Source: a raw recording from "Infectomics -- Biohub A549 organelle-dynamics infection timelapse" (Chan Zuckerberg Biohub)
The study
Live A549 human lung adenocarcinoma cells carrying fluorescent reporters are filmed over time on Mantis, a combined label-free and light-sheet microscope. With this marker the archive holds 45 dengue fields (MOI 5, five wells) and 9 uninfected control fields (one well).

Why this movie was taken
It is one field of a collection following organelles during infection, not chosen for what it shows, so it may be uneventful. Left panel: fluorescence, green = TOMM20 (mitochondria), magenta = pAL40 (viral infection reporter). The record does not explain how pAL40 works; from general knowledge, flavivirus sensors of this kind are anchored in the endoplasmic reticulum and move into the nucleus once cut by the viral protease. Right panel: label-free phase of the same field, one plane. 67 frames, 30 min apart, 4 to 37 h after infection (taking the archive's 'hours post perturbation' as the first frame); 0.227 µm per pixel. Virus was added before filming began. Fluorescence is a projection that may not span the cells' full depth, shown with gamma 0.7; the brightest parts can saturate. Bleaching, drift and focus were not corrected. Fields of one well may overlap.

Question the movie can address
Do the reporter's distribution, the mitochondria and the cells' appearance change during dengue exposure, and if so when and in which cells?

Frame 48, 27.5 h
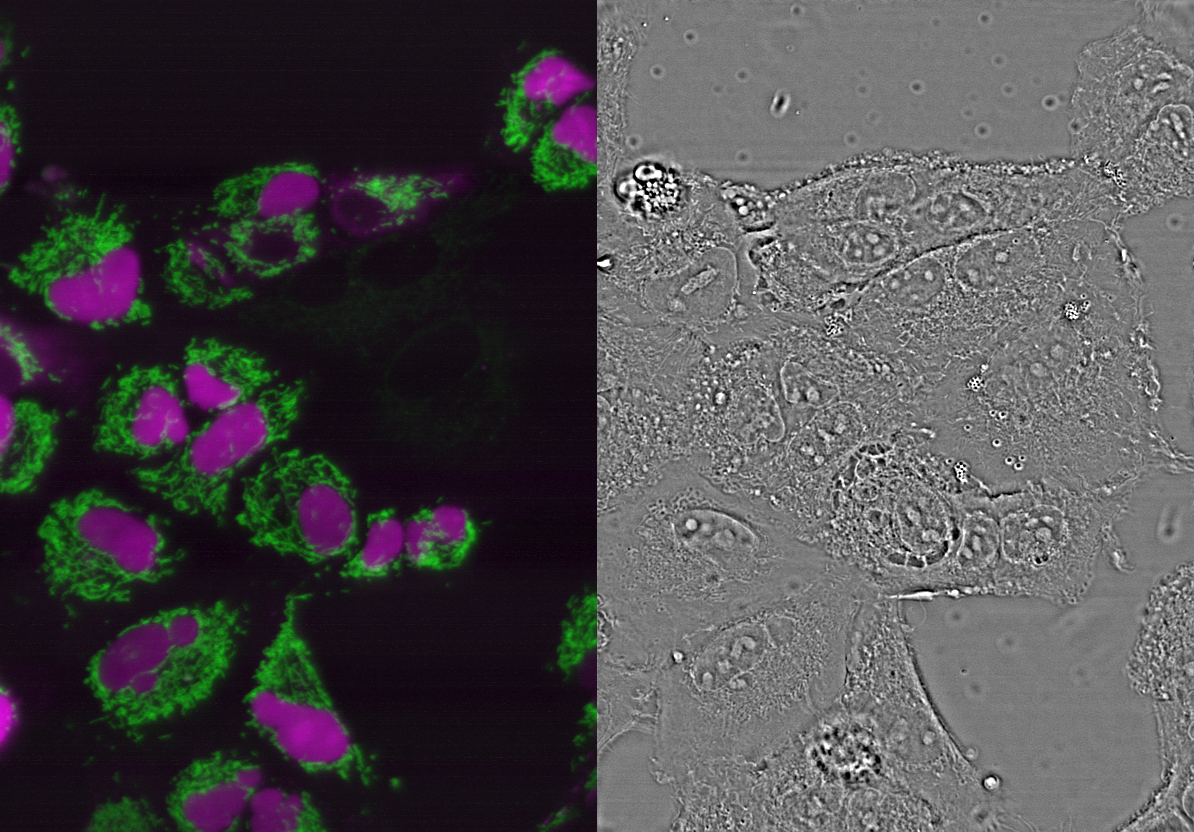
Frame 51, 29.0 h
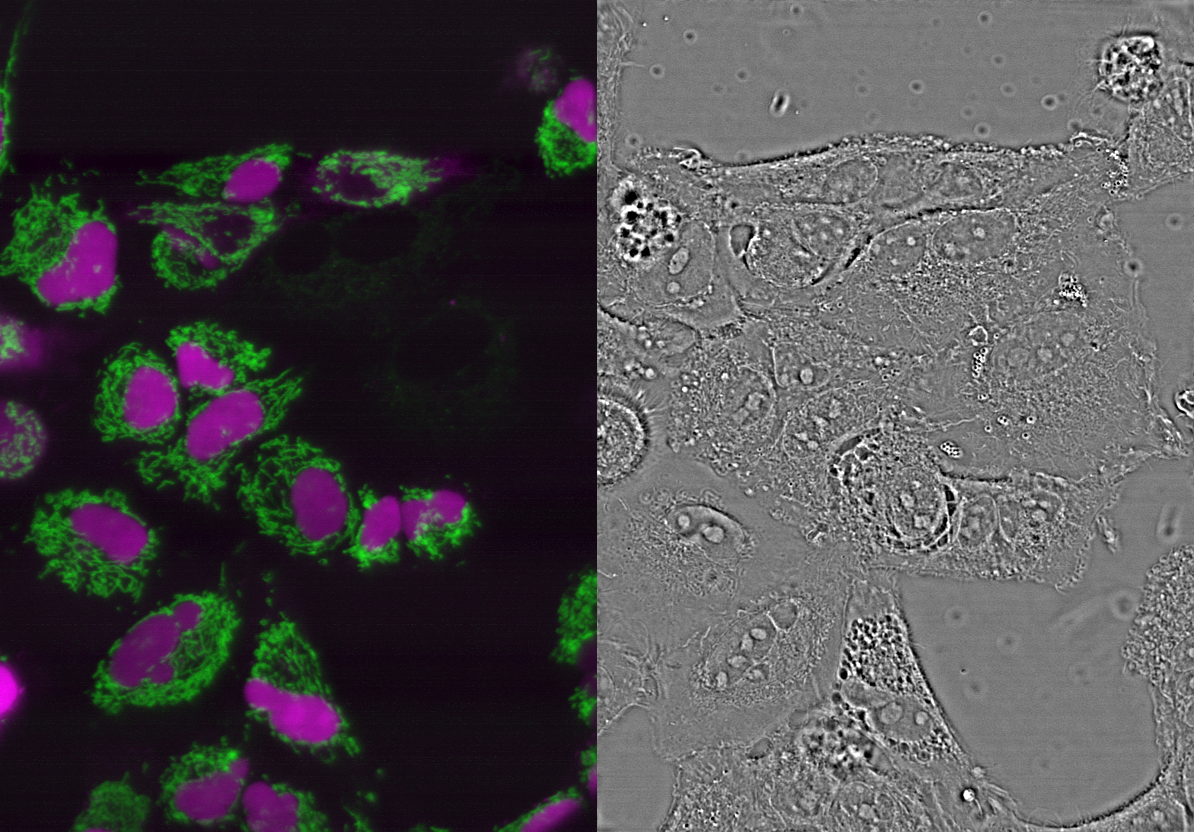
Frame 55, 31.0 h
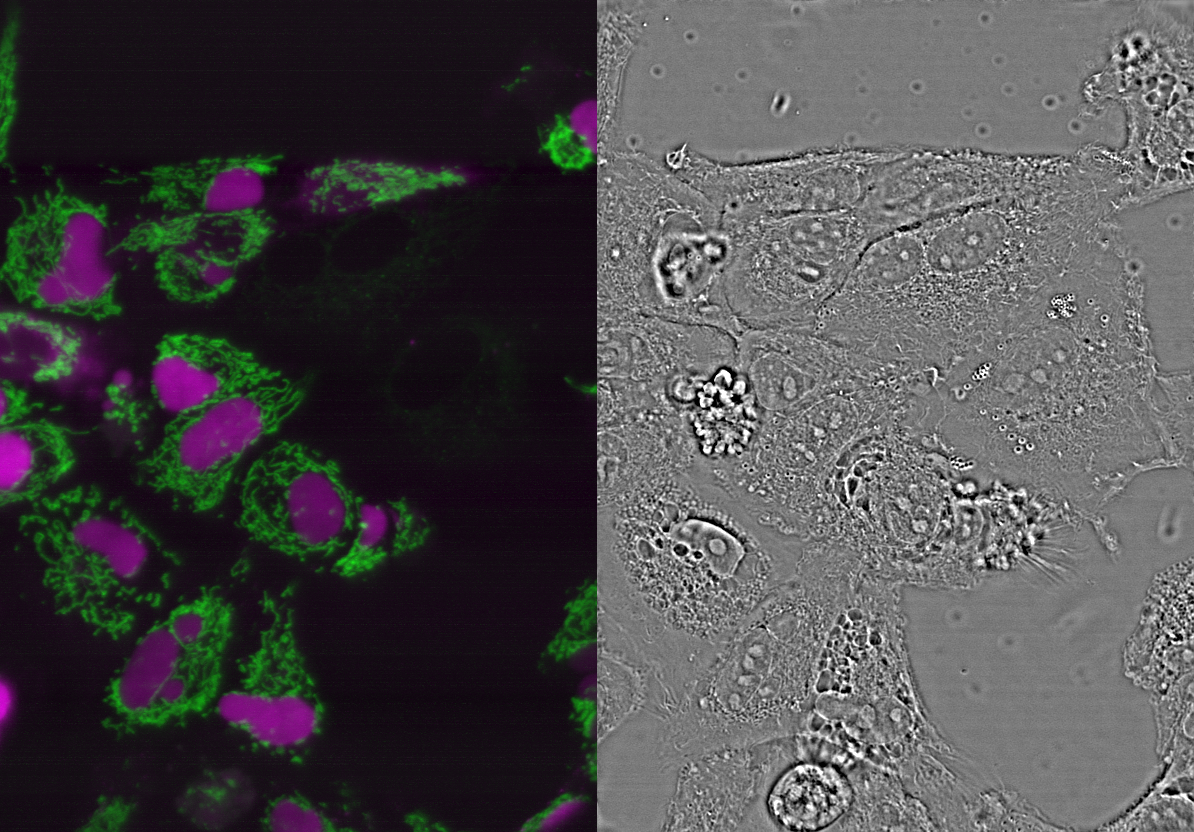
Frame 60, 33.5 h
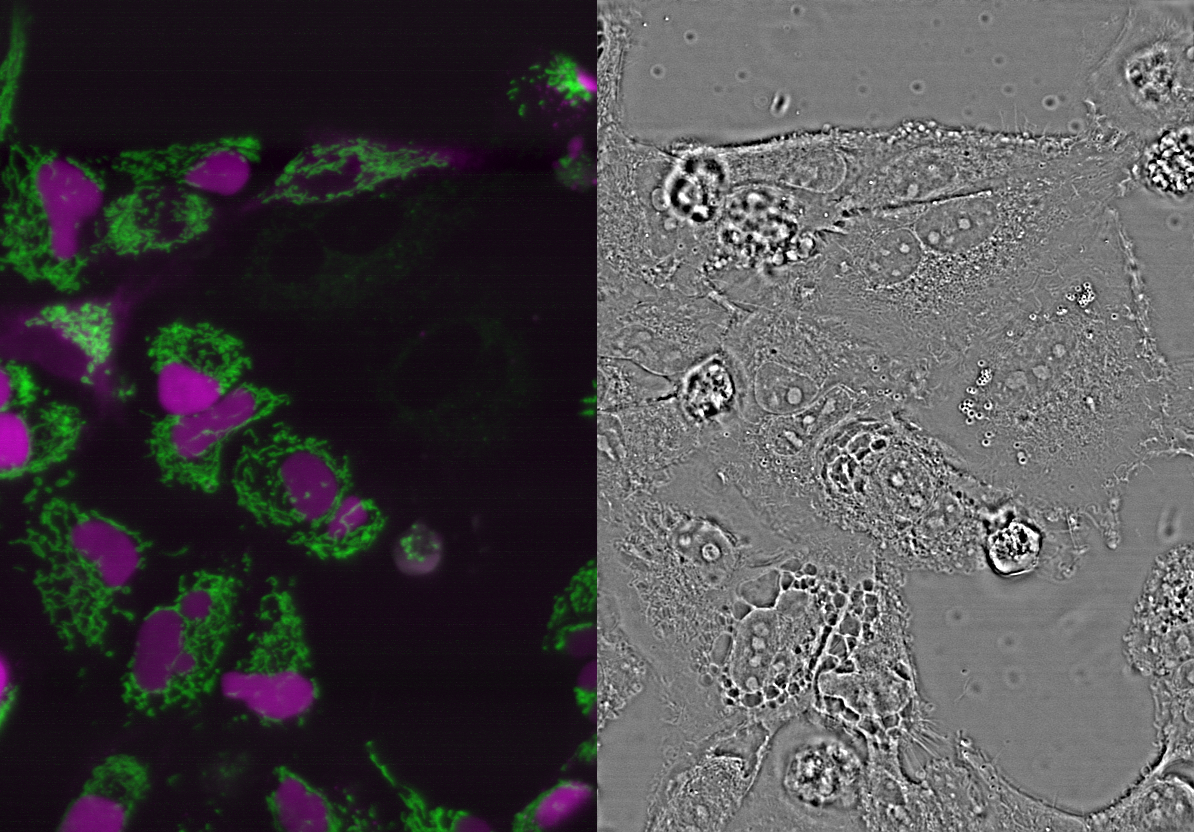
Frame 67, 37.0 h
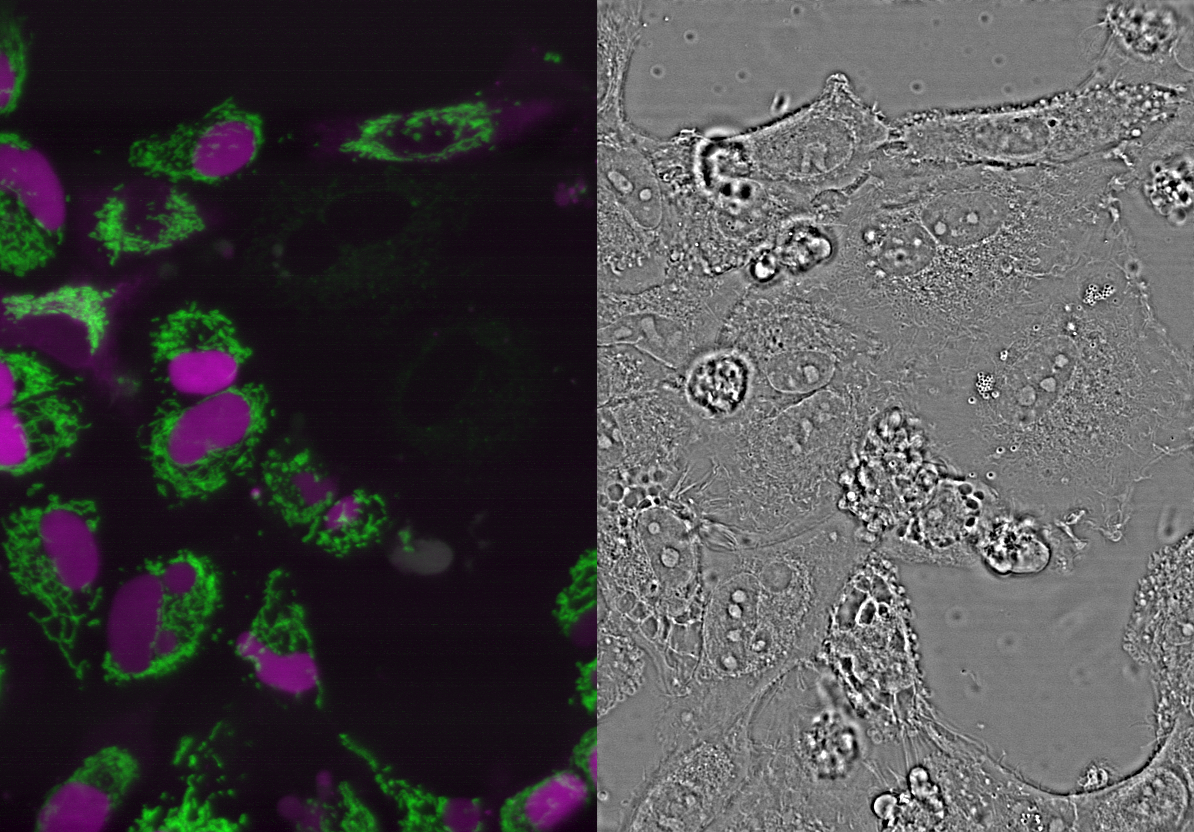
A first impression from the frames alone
Extensive vacuolation collapses within about an hour without killing the cell, and can return. Seen: the upper droplet-filled cell has a chain of large vacuoles around its nucleus at 34 h and is largely clear at 35 h, still spread with a filled nucleus and mitochondria. The large left-hand cell clears by 33.5 h and vacuolates again from about 35 h, while the tapered cell in contact never clears. Inference: such rapid clearing fits fluid-filled compartments that empty or fuse with the surface (macropinosomes, swollen endolysosomes) better than slow ER repair. A one-plane phase image could miss vacuoles that move out of focus.

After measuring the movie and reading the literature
Dengue-exposed cells fill with vacuoles; some clear
Late in dengue exposure some cells filled with large bubbles, and 6 of 10 that were followed by eye lost nearly all of them within a few hours without dying at once, while 2 stayed full and 2 collapsed or began to.

What could not be tested comes first. There is no marker for the vacuole membrane or contents and no z-stack, so the compartment is unknown. There is one control well, and automatic counts did not separate dengue from control because granules in controls trigger them, so the link to infection rests on inspection by eye.

What is seen: late in dengue exposure, spread A549 cells develop a froth of phase-dark vacuoles around the nucleus. Of ten such cells followed in four wells, chosen by eye, six cleared, two were still full at the end, and two died or were blebbing. The reader's two cells are real. In the central one, vacuole-scale phase contrast peaks at 40.7 at 33 h, is 35.0 at 34 h and 17.6 at 35 h, against 11-12 before. The left one falls from 32.0 at 32.5 h to 17.9 at 33.5 h and climbs to 31.5 by 36.5 h, the only recurrence among the six. The tapered neighbour stays at 32-40. One hour covers the steepest part; the full fall takes 1.5-2 h and does not reach the old baseline.

Defocus is unlikely, since nucleoli and the touching cell's vacuoles stay sharp. The measured B3 case repeats the course: 18.1, 41.0, 22.8 at 26, 28.5 and 31 h. B2 and B4 add three cases by eye. Two uninfected fields from one well show no froth in ten full-field frames each.

Survival is claimed only for the period filmed, 2-3.5 h after clearing in the main movie. One B2 cell lost part of its vacuoles and contracted and died half an hour later.

Nuclear area dips and recovers around the episodes, but the relation is weak overall, partly mistimed, and total nuclear signal falls too, so the projection may contribute. It is not offered as evidence of squeezing.

The reader's preference for endocytic compartments over ER is undecided. A review holds dengue vacuoles to be presumably ER-derived and Zika vacuoles are called ER-derived, while transient BK polyomavirus vacuoles are endolysosomal.

The record has no paper. Dengue vacuolation and transient vacuolation are both known. What may be new is single-cell reversal in dengue-exposed cells, not found in seven searches; Monel 2017 and the older dengue papers were not opened. A decisive test would be 3D imaging every 1-2 minutes with ER-lumen, LAMP1 and dextran labels, and several control wells.

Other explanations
1. Dilated ER or nuclear envelope (0.45). For: a review calls dengue and West Nile vacuoles presumably ER-derived (PMC5342458) and another calls Zika vacuoles ER-derived (PMC6971992); vacuoles abut scalloped nuclei. Against: none decisive; the cleaved reporter outlines no vacuole.
2. Swollen endolysosomes or macropinosomes (0.45). For: transient BK polyomavirus vacuoles are endolysosomal and negative for an ER lumen marker (PMC11581322); vacuoles look separate and enlarge. Against: no ruffling or inward movement from the edge was resolved at 30 min.
3. Focus, or vacuoles leaving the one phase plane (0.05). Against: nucleoli and the touching cell stay sharp; a second channel changes too.
4. Lipid droplets (0.02). Against: vacuoles are phase-dark; granules in these cells are bright or bright-ringed.
5. Culture density, light or medium stress rather than virus (0.2). Against: not seen in controls at the same times. For: controls are denser and from one well.
6. Clearing as prelude to death. For: 1 B2 cell died within 1 h of partial thinning. Against: none of the 6 cleared cells was seen to die in the frames viewed after clearing, but follow-up is short.

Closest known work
NEAREST OPENED: PMC5342458 (passages read), a review that lists dengue among vacuolating viruses, presumably from ER components, mechanism unknown, and divides vacuolation into transient and irreversible. Same: dengue vacuolation, and reversal as a known class. Left as new: reversal (6 of 10 followed cells) and recurrence (1 of 6) in single dengue-exposed cells.
PMC11581322 (passages read): BK polyomavirus; transient endolysosomal vacuoles, mainly reversed by 36 h, little impact on death. Same: virus-linked and reversible. Differs: virus, massive-uptake trigger, population timing.
PMC6971992 (passages read): cites Monel et al. 2017 (not opened), time-lapse of ER-derived vacuoles in Zika-infected cells ending in paraptosis-like death. Same: flavivirus, live imaging. Differs: ends in death; no clearing in the passages read.
PMC8121593 (abstract only): dengue exposure vacuolates monocytic phagocytes through TNF-alpha.
PMC10803372 (abstract only): rapid, reversible drug-induced vacuolation by PIKfyve inhibition.
PMC7212415 (abstract only): RGNNV lysosomal vacuoles with cell death.

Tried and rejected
Results against or not supporting the reading:
- Automatic clustered-blob counts were about as high in controls as in dengue, from granules; dark-region counts differed only in A4. Absence in controls rests on unblinded viewing of 10 full-field frames per movie.
- Nuclear squeezing is not established. Rank correlation of area and ring score over 26.5-37 h was not significant in the central and left cells (rho -0.22, p 0.32; -0.35, p 0.11) and was in the tapered cell (-0.66). Step-to-step r was -0.57, -0.46 and -0.59. The left nucleus was already shrinking before vacuoles were visible, and the central nucleus was smallest about 1 h before peak vacuolation and ended larger than before. Total nuclear reporter signal fell with area (left: 804 at 29 h, 499 at 31.5 h, 707 at 35.5 h), so part of the nucleus may have left the projected depth. The ring follows the nucleus, so the two measures are not independent.
- Core texture inside the nucleus also rose with ring score in the central and tapered cells (rho 0.63, 0.73), so some of the texture score may be overlying vacuoles or general contrast.
- Tracking failed in B4 and switched nuclei in the upper-left B2 cell; the mid-left B2 score at frame 55 is a neighbouring dying cell.
- 'Empty background' windows were invaded by cells or debris late and are not used.
- Reporter channel outlines no vacuoles.
Could display or processing produce it? Phase is one plane, so vacuoles above or below are missed, but simultaneous sharp vacuoles in a touching cell argue against this. The fluorescence projection could alter apparent nuclear area, as above. No averaging was applied; every frame from 51 except 52 was viewed.

